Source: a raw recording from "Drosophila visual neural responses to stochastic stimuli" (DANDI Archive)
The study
The authors image neurons of the motion-detection circuit in the optic lobe of living fruit flies during visual stimulation. They alter ion channel expression in single cell types to ask how the timing of inputs to the direction-selective T4 and T5 cells relates to the speed tuning of motion detection.

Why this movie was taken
It is one of many recordings collected to measure visual responses in individual cell types, with and without channel manipulation. This is a control female (Mi1_GC6f, no manipulation listed). Mi1 neurons, excitatory medulla inputs to T4, carry GCaMP6f (brighter when calcium rises); two-photon excitation at 930 nm. One greyscale fluorescence panel, 59.69 s, 195 frames, each the average of 4 raw frames (about 0.31 s per frame at the stated 13 Hz; a series header says 3 Hz, taken to be an error), so faster changes are blurred. The stimulus during this clip and its timing are not stored. Scale not recorded; orientation may be rotated or mirrored. Smoothed by 1 px, fixed contrast, enlarged 2x. Frames appear already motion-corrected, which can leave black margins and jumps; bleaching is not corrected. Horizontal stripes or uniform flicker are probably stray stimulus light. The excerpt was not chosen for its content and may be uneventful.

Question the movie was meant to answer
How does calcium in Mi1 neurons of an unmanipulated fly vary over time during a visual stimulation session, and where in the field?

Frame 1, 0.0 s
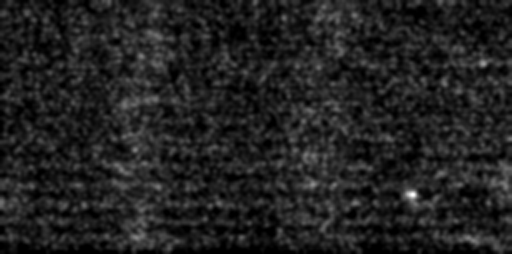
Mi1 neurons repeat once per column across the fly's medulla, so each one reports brightness from about one point in visual space. Known work shows that L1, which is inhibited by light, releases glutamate that inhibits Mi1 through GluClα chloride channels, with the GABA receptor Rdl also helping to make the response ON-selective [PMC6845231]. When light increases, L1 quiets and Mi1 depolarises, calcium enters through voltage-gated channels, and Mi1 releases acetylcholine onto T4 dendrites in layer M10. Mi1 also branches in M1 and M5. The timing of its response relative to T4's other inputs helps set the speed at which motion is best detected, and the wider study shifts that timing by changing ion channels. This fly is the unmanipulated reference.

At this moment the Mi1 population appears to hold low calcium, with GCaMP6f barely above noise. Two faint, broad bands of neurite signal cross the field, probably two arbor layers cut side by side, but their identity cannot be assigned. Within them no row of active columns stands out. One compact spot just beyond the second band is much brighter; it could be a calcium-loaded process, a cell with high expression, or autofluorescent material, and only change over time could separate these. The fine horizontal striping is probably stray stimulus light, not neural activity.

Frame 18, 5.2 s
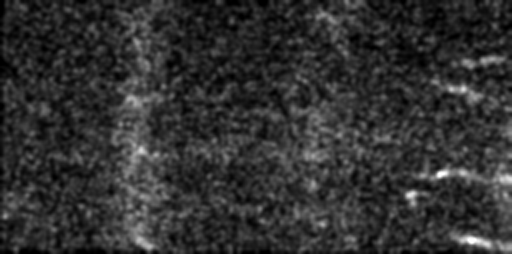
Several Mi1 neurites brighten together at 4.6 s and stay raised at 5.2 s, the first change here that exceeds frame-to-frame flicker. At least four thin processes beyond the second band reach roughly two to four times their resting signal, and the first band strengthens along its length, most in its lower half, while the second changes much less. Traces of some of these processes were visible earlier, so they did not newly grow.

The regular striping stops in the same frame, and the background begins to swing between darker and brighter from one frame to the next. If that background is stray stimulus light, a steady or fast-flickering display has probably given way to slower brightness changes, and each bright excursion could release many Mi1 cells from L1's inhibition at once, letting calcium enter across several columns. The fine processes are probably axons or cell-body fibres; the layer order is still unassigned.

The compact spot does not brighten with them. Its brightness varied just as much before the rise, so it behaves like material that does not report this calcium change, and it gives no evidence that a focus shift brought the fibres into view.

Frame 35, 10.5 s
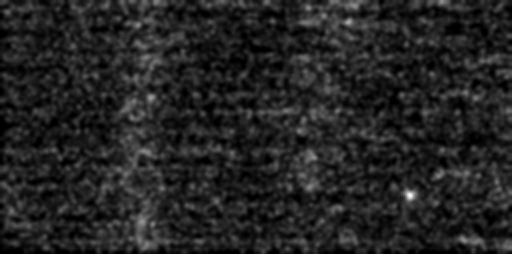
Mi1 signal rises and falls several times within one raised phase: fibres and first band peak at 5.5 s, sag by 6.2 s, recover partly, reach a low at 7.1 s, climb to their strongest at 8.9 s and are back near baseline by about 10.2 s. The last peak is uneven, strongest in the lower half of the first band and in the processes, so neighbouring columns probably received different drive or differ in how well they are in focus.

The stray light, probably a proxy for the display, fluctuates through this phase, and Mi1 signal follows it by about one frame (correlation about 0.9): the background is brightest at 8.6 s and Mi1 peaks at 8.9 s. That order fits ON-driven calcium entry, with extrusion and GCaMP6f unbinding clearing the signal over about 1 s once drive ends. The light does not simply switch on: its mean is only slightly above that of the low period, so Mi1 is probably following brightness changes around a similar mean.

The second band rises too, but only by about a quarter to a third. The compact spot scatters at random and is bright at the 8.9 s peak, so it does not oppose the neurites. Striping returns at 10.2 s as the response ends.

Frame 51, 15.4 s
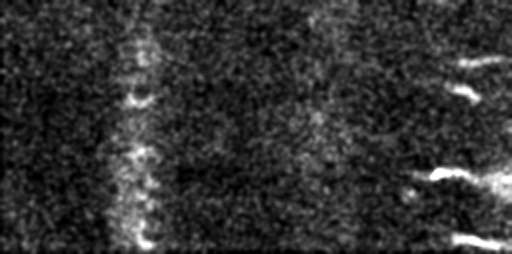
Mi1 neurites stay near baseline until 14.5 s, then brighten within 0.9 s: four processes beyond the second band stand out strongly, and the first band resolves into compact, partly crescent-shaped profiles. These are probably arbor branches of separate columns. Some lie roughly level with the bright processes, as expected if the same Mi1 cells link them, although the fibres between cannot be followed in single frames.

Striping stops at 14.8 s, in the frame where the fibres first rise, about 10 s after the previous onset. A repeated change in the display has therefore probably renewed the brightness swings that relieve many Mi1 cells of L1 inhibition together.

The second band also strengthens by 15.4 s, faintly and diffusely. In other flies Mi1 shows calcium responses in M1, M5 and M9/10 [PMC6845231], so a shared response in both bands, unequal in size, is what a calcium signal should give. The compact spot keeps its average brightness through the onset and was no dimmer just before it, so it offers no support for tissue drifting through focus.

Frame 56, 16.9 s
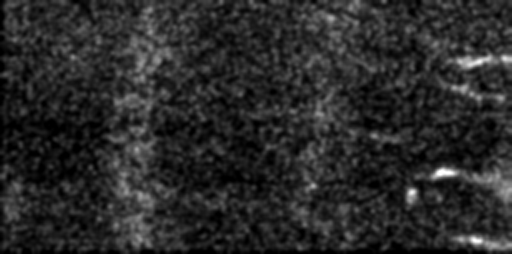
Mi1 signal falls unevenly over these 1.5 s. The first band declines steadily to about half its 15.4 s strength, losing its crescent-shaped profiles by 16.3 s. The fibres diverge: the second from the top fades from the start, the uppermost nearly doubles to a peak at 16.6 s, and the one nearest the compact spot holds until 16.6 s. All four are weaker than at 15.4 s by 16.9 s except the uppermost. So large a divergence suggests that neighbouring columns saw different light histories, or that calcium is cleared at different rates in branches and fibres.

The stray light dims sharply at 16.6 s, one frame before most fibres drop, which fits a lapse in ON drive followed by extrusion and GCaMP6f unbinding.

Another fibre, running out of the second band, becomes clearer by 16.0 s while the first band declines. It probably belongs to a further Mi1 cell with its own time course, and it shows that neurites attached to the second band respond as well. The compact spot scatters without a trend, so these gains and losses need not mean that tissue is moving through focus.

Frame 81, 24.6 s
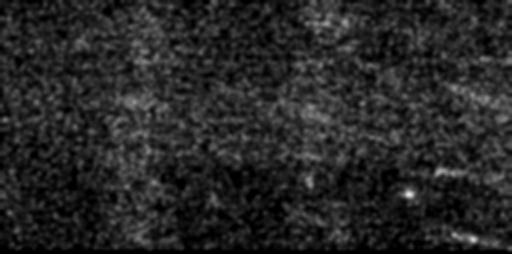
Mi1 neurites fluctuate at a lower, still raised level for about 2.5 s, then drop to baseline: fibres sag at 17.8 s, recover at 18.2 to 18.5 s, sag again around 19 s, return at 19.4 s and are at rest by 20.3 s. The average fibre signal from 17.2 to 19.4 s is clearly below the 15.4 to 16.6 s level although mean stray light is about the same, so Mi1 may be adapting to the changed contrast, unless the display varied faster than these frames resolve.

The final loss occurs in fibres and first band together within about 1 s as striping returns. Excitatory drive has probably ended in several columns at once, with L1 inhibition back near its resting level and extrusion emptying the fibres. Mi1 then rests for about 4 s while the striping persists.

At 24.6 s the lower two processes begin to rise again, in the same frame that striping gives way to a broad haze. The haze crosses tissue between the bands, so it is probably stray light, but its arrival with the fibre signal makes a new calcium response likely. The second band falls and rests with the others. The compact spot shows no matching change.

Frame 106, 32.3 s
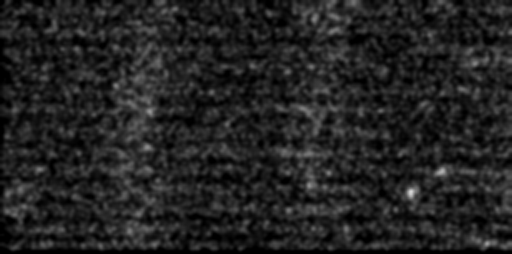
Mi1 neurites complete a third raised phase, lasting about 5 s. Fibres and first band peak at 24.9 to 25.2 s, dip at 25.5 s, peak again at 26.8 s, fall to a low at 27.4 s, recover at 28.6 to 28.9 s and are near baseline from 29.5 s. Earlier onsets came at 4.6 and 14.8 s, so this 10 s recurrence suggests stimulus-locked calcium entry, followed by extrusion once drive ends.

The stray light helps explain the swings inside the phase: it dims at 25.2 to 25.5 s around the first dip and brightens at 26.5 s just before the second peak. Its mean is no higher than in the striped period, so Mi1 is probably not responding to a lasting increase in light. Because Mi1 answers increments far more than decrements, slow fluctuations around an unchanged mean can still raise its average calcium, while a steady or fast-flickering display leaves it near rest.

The second band rises by roughly a fifth to a quarter during the phase, weakly but with the same timing. The compact spot shows no consistent change.

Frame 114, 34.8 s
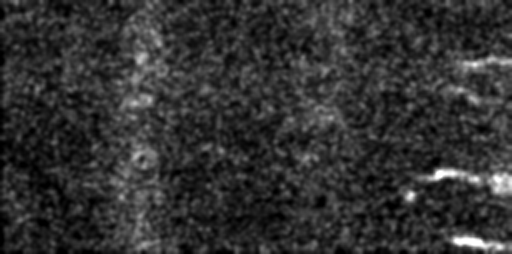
Mi1 cells in several columns brighten abruptly for a fourth time. The processes stay near baseline through 34.5 s, then at least four stand out at 34.8 s, one continuous with a thick patch that may be another arbor or a larger branch. In the first band, compact profiles appear along with a ring, probably branches surrounding a column's unlabelled core. Rises near 5, 15, 25 and now 35 s strengthen the case for stimulus-locked calcium entry, with L1 inhibition probably lifting from many columns at once.

Striping weakens from about 33.5 s but is replaced by broad haze only at 34.8 s, in the frame where the fibres rise. The change in drive therefore probably came then; with 0.31 s averaging, a response within the same frame says nothing about Mi1's true latency.

The second band turns diffuse and slightly stronger with the others. The compact spot stays round and fairly bright, as it also does during rest, so nothing here suggests that a focus shift made the fibres appear.

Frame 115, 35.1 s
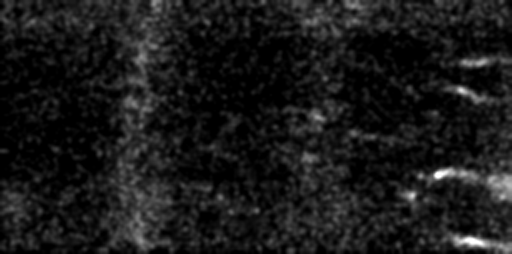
Mi1 cells hold their raised signal through this 0.3 s step. All four bright processes persist, one of the upper pair strengthens while its neighbour and the thick patch weaken slightly, and a faint extra fibre emerges just beyond the second band. If this is calcium, entry is roughly balancing extrusion, although GCaMP6f unbinds slowly enough that one frame cannot show whether drive continues.

The stray light falls to about a third of its previous level in this frame, and the tissue between the bands darkens with it, yet the fibres do not fall at the same moment. Their signal is therefore not stray light leaking into the image; a lapse in the display would be expected to reach Mi1 calcium only after a delay.

The first band stays raised along its length but loses its ring and compact profiles, while the second band regains small bright points. Changes this fine within one frame are within the noise of so dim an image, and the ring lasted only one frame, so my reading of it as branches around a column's core was too confident.

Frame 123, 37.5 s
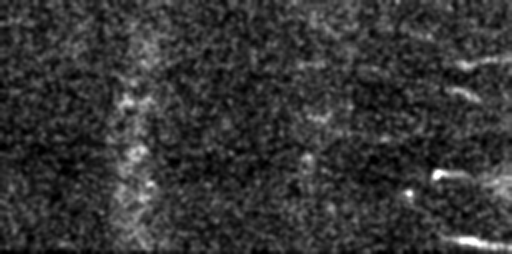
Mi1 cells lose and then regain their raised signal. All four processes dim sharply by 35.4 s, fluctuate at a low but still raised level, with another low at 36.9 s, then recover by 37.2 to 37.5 s, when the lowest process is especially strong.

These swings follow the stray light by about one frame. The background was darkest at 35.1 s, just before the first drop; it dims again at 36.6 s before the second low, and brightens at 36.9 s before the recovery. If it tracks the display, each dimming probably restores L1 inhibition and stops calcium entry, so extrusion and GCaMP6f unbinding clear the signal, and each brightening lifts the inhibition again.

Rises near 5 and 15 s were also followed by dips and recoveries, though with different timing, so the raised phase probably contains several light changes.

The first band regains compact profiles by 37.2 s, probably branches in separate columns, and they exceed the field-wide haze at 37.5 s. The second band shows only small arcs. The compact spot varies independently of the neurites.

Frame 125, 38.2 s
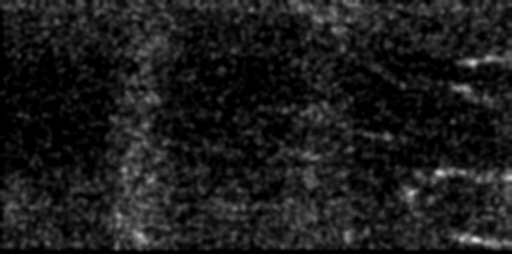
Mi1 cells hold their peak to 37.8 s and then decline, but do not return to baseline. The uppermost fibre is still strengthening at 37.8 s while the lowest already weakens, and all four still stand out at 38.2 s. The stray light falls steadily from 37.5 to 38.2 s, so drive has probably weakened as L1 inhibition partly returned; extrusion then outpaces entry while GCaMP6f unbinding slows the visible fall.

The first band loses its compact profiles step by step yet remains brighter than the tissue beside it. Part of its dimming is shared by that neighbouring tissue and is stray light, but its lower half still loses about a quarter of its signal once that is allowed for, so Mi1 calcium falls there too.

The process nearest the compact spot loses its bright tip and appears longer and thinner, while the thick patch beyond it fades along with it. That patch is therefore probably a larger branch or out-of-focus stretch of this fibre rather than a separate arbor. The second band again shows no clear change over this short step.

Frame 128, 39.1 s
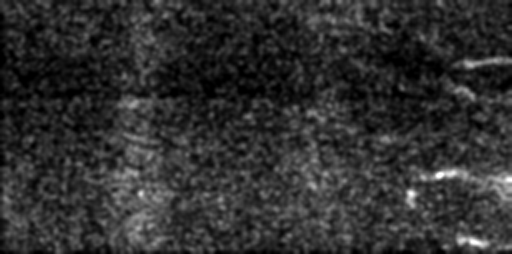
Mi1 cells dip briefly at 38.5 s and recover by 38.8 s, so the decline I inferred at 38.2 s did not continue. Three of the four processes dim at 38.5 s, the uppermost close to rest, while the lowest barely changes. By 38.8 s the dimmed fibres have largely recovered.

The stray light shows the same sequence one frame earlier: it was low at 38.2 s and bright again at 38.5 s. The swing is therefore probably a short lapse and return of ON drive, with L1 inhibition briefly restored. It is fast for GCaMP6f but not too fast: a filter of about 0.2 s is used to model this indicator in medulla neurons [PMC10256145], shorter than one frame here.

The first band dips and recovers with the fibres, mainly in its lower half, then falls slightly by 39.1 s, as most of the fibres do. Haze ending at a straight edge across all layers at 39.1 s probably marks stray light switching during the scan, not Mi1 activity. The second band shows no clear response to so short an event.

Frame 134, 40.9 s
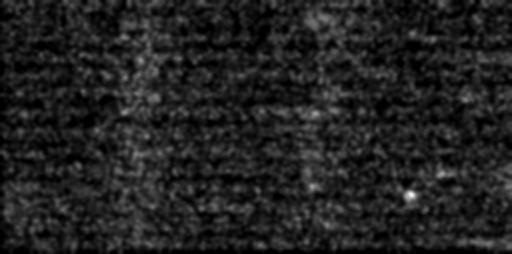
Mi1 cells reach one last peak and then lose their signal, ending the fourth raised phase. At 39.4 s all four processes are very bright and the first band shows compact profiles in its lower half, where the neighbouring tissue is dark, so stray light does not explain them. The peak follows bright stray light at 39.1 s by one frame, as expected if L1 inhibition had just lifted.

The fall is quick: fibres and band are clearly dimmer at 39.7 s, mostly faded by 40.0 s and near baseline by 40.6 s, with only faint traces of fibres lingering. If this is calcium, L1 inhibition returned to its resting level, entry stopped, and extrusion plus GCaMP6f unbinding set the decay, roughly halving the excess signal in each 0.3 s frame.

Striping returns at 39.7 s as the signal falls. With earlier raised phases, this fits roughly 5 s blocks of strong and weak drive. The compact spot does not follow this rise or fall, so focus movement does not explain the loss. The second band peaks weakly at 39.4 s with the others and then falls back.

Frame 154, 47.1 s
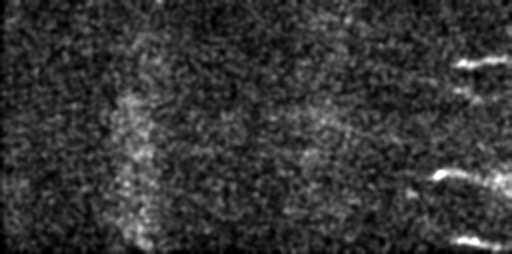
Mi1 cells rest at low calcium until 44.3 s, then enter a fifth raised phase on schedule. Fibres rise at 44.6 s as striping gives way to haze, and by 44.9 s all four processes and the first band are bright. Onsets near 5, 15, 25, 35 and 45 s make a stimulus-locked calcium response the best explanation, with L1 inhibition probably lifting from many columns together.

The processes weaken to a low at 45.8 s and then climb steadily to strong signal at 47.1 s, resembling the early dip after the fourth rise. The stray light is darkest at 45.5 s, one frame before the low, so drive probably lapsed and returned. The second process from the top looks broken into two pieces at 47.1 s, but its total signal has recovered to its onset level.

The first band ends strongest in its lower half, suggesting uneven drive or focus across columns. The second gains a little beyond the haze. The compact spot happens to be dim at 47.1 s, but its brightness does not follow the fibres across the phase.

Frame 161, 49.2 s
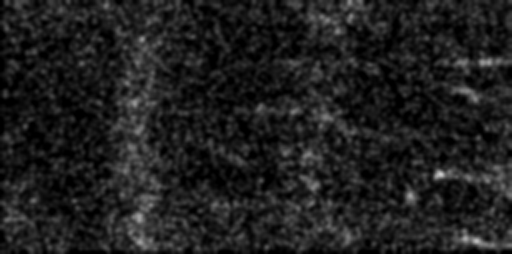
Mi1 cells peak at 47.4 s, dip, surge and then lose most of their signal within the fifth raised phase. All four processes are weaker at 47.7 s than at 47.4 s, then all four are bright at 48.0 s, when the first band shows its strongest compact profiles of this phase. Both then weaken step by step to 49.2 s. If this is calcium, drive returned briefly, then L1 inhibition probably resumed, leaving extrusion and GCaMP6f unbinding to set a decline of about 1 s.

The stray light fits this order: it dips at 47.4 s, is at its brightest at 48.0 s and drops sharply at 48.3 s, before most of the loss. The loss is uneven: one pair of profiles in the first band outlasts its neighbours until 48.6 s, and the second process from the top peaks one frame after the others. Columns may differ in drive or in clearance.

Ten seconds earlier the fibres were still strong, but the stray light was brighter then too, so the display probably does not repeat exactly from one phase to the next. Without clear striping, this may be another dip rather than the phase's end. The second band rises with the 48.0 s surge, much more weakly.

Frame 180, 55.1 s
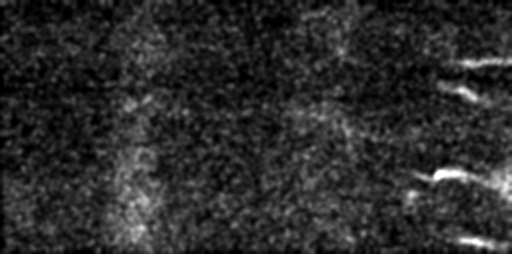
Mi1 cells finish losing their signal, rest at low calcium for about 4 s, then enter a sixth raised phase. The processes reach baseline at about 50.2 s and stay there through 54.5 s, so the fall I thought might be another dip at 49.2 s was the phase's end. Fibres and first band rise at 54.8 s and all four fibres are bright by 55.1 s. This sixth onset on the 10 s rhythm further supports stimulus-locked calcium entry, probably as L1 inhibition lifts from many columns together. The strong response, from a resting level that has barely changed, also shows that bleaching or adaptation has not abolished it.

Striping fills the rest period and gives way to slower brightness changes at the onset, as in earlier phases. The first band rises less than the fibres relative to its resting level, mainly in its lower half, and a faint ring appears there, too brief to interpret. The second band gains only diffuse signal. The compact spot varies from frame to frame during rest, when the fibres do not, so its variation does not measure their calcium.

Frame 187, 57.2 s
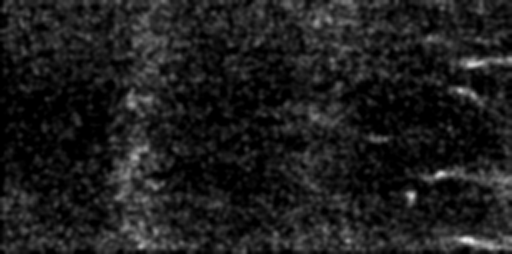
Mi1 cells fluctuate within the sixth raised phase: the fibres dim slightly by 55.7 s, especially the upper pair, then build to a peak at 56.6 s, strongest in the uppermost and lowest fibres. The first band now brightens with them and shows crowded compact profiles in its middle and lower parts, so arbors and fibres respond together. The stray light dips at 55.4 s and is bright at 56.0 to 56.3 s, one frame before each change, so L1 inhibition probably returned briefly and then lifted again.

The peak collapses by 56.9 s, when the upper pair nearly vanishes and the fibre nearest the compact spot shrinks to a bead on a thin strand. By 57.2 s the upper pair partly recovers while that fibre stays weak. The frame-averaged light does not predict so deep a collapse; light changes within the frame, unequal drive between columns, noise or slight movement could each contribute. The compact spot does not follow either change.

A short fibre stretch beyond the second band stands out at 57.2 s mainly because the stray light around it has dropped. The second band itself rises and falls weakly with the peak.

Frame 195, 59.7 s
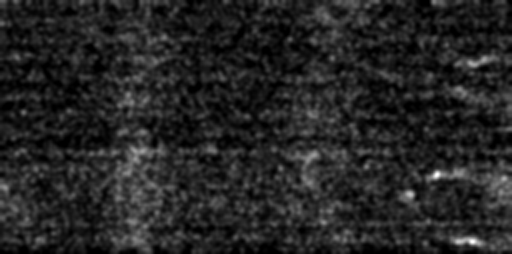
Mi1 cells keep fluctuating through the end of the sixth raised phase. All four fibres fade to a low at 57.5 to 57.8 s, recover by 58.5 s, weaken at 58.8 s, and are bright together at 59.1 to 59.4 s, when the first band regains compact profiles in its lower half. Each step follows the stray light by about one frame, including its deep dimming at 57.2 s and its brief dimming at 58.5 s. If the light tracks the display, L1 inhibition probably returned and lifted repeatedly, with extrusion and GCaMP6f unbinding shaping each fall.

At 59.7 s striping returns and the fibres and first band weaken, as they did at 39.7 s, so strong drive is probably ending on schedule, although the recording stops before the decay can be seen. The second band shows only a faint arc, and the compact spot does not follow the swings.

Overall, six raised phases of about 5 s on a 10 s rhythm, present in the fibres and first band and weakly in the second, best fit stimulus-locked Mi1 calcium. Within phases, Mi1 signal follows stray light with a delay of about 0.3 s, which slow brightness changes can explain and tissue movement cannot.

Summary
Mi1 cells relay light increases to T4. In known work, light quiets L1, which relieves Mi1 from inhibition through glutamate-gated chloride channels, with GABA receptors contributing [PMC6845231]; Mi1 then depolarises, calcium enters and acetylcholine is released. Here GCaMP6f reports the calcium step; L1 activity and transmitter release are not seen.

Mi1 calcium probably rose in six phases, beginning at 4.6, 14.8, 24.6, 34.8, 44.6 and 54.8 s. Each completed phase lasted about 5 s, and the sixth was weakening when recording stopped. Fine fibres, probably axons or cell-body fibres, roughly tripled on average, and the first arbor band rose with them. They dipped and recovered within phases, then returned to baseline within about 1 s. Response size and resting level showed no steady decline, so bleaching did not shape the result. A compact bright spot varied at random, unrelated to the fibres, and no matching displacement was found, so movement does not explain the rhythm, though small focus shifts cannot be excluded.

Fine striping marks the rest periods and slower brightness swings mark the raised phases, with nearly the same mean stray light. Mi1 was therefore probably driven by brightness fluctuations, not by a lasting increase in light. Within phases its signal followed the stray light by one frame, about 0.3 s (correlation 0.68).

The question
Largely answered for time, partly for place. Mi1 signal alternates between about 5 s raised and 5 s low, with faster swings of about 0.3 to 3 s that follow brightness. Peaks at 5.5, 8.9, 15.4, 26.8, 39.4, 48.0 and 56.6 s and the flat rests between phases show this best. The rise over rest is about twofold to threefold in four fibres beyond the second band, about twofold in the lower half of the first band, about a third in its upper half, and only a fifth to a third in the second band, but all share the timing. Fainter fibres run out of the second band and respond too, as expected for Mi1 axons linking layers. Stimulus locking is inferred from regularity and stray light, since stimulus timing is missing; one other control fly also showed a clear 10 s rhythm. Layer identity, column-by-column responses and true latency cannot be determined at 0.31 s per frame.

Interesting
1. The second band responds less than the first band's lower half. Two other control flies did not show a smaller response in the second band, so this is probably not a general Mi1 property; expression, focus or out-of-focus background could explain it. I am fairly confident of the difference, not its cause. Imaging all layers with a calcium-insensitive red marker would test this.

2. In the second phase the fibre signal falls by about 40% after 16.6 s although mean stray light is unchanged. Adaptation to contrast or faster stimulus structure could cause this; other phases do not show it as clearly. Confidence in the cause is low. Repeating identical stimuli with recorded timing would separate them.

3. Neighbouring fibres can diverge: from 15.4 to 16.6 s the uppermost nearly doubles while the next falls by almost half. They may belong to columns seeing different light, or shift slightly through focus. Confidence is low. Receptive-field mapping of each fibre, with fast volumetric imaging, would distinguish these.

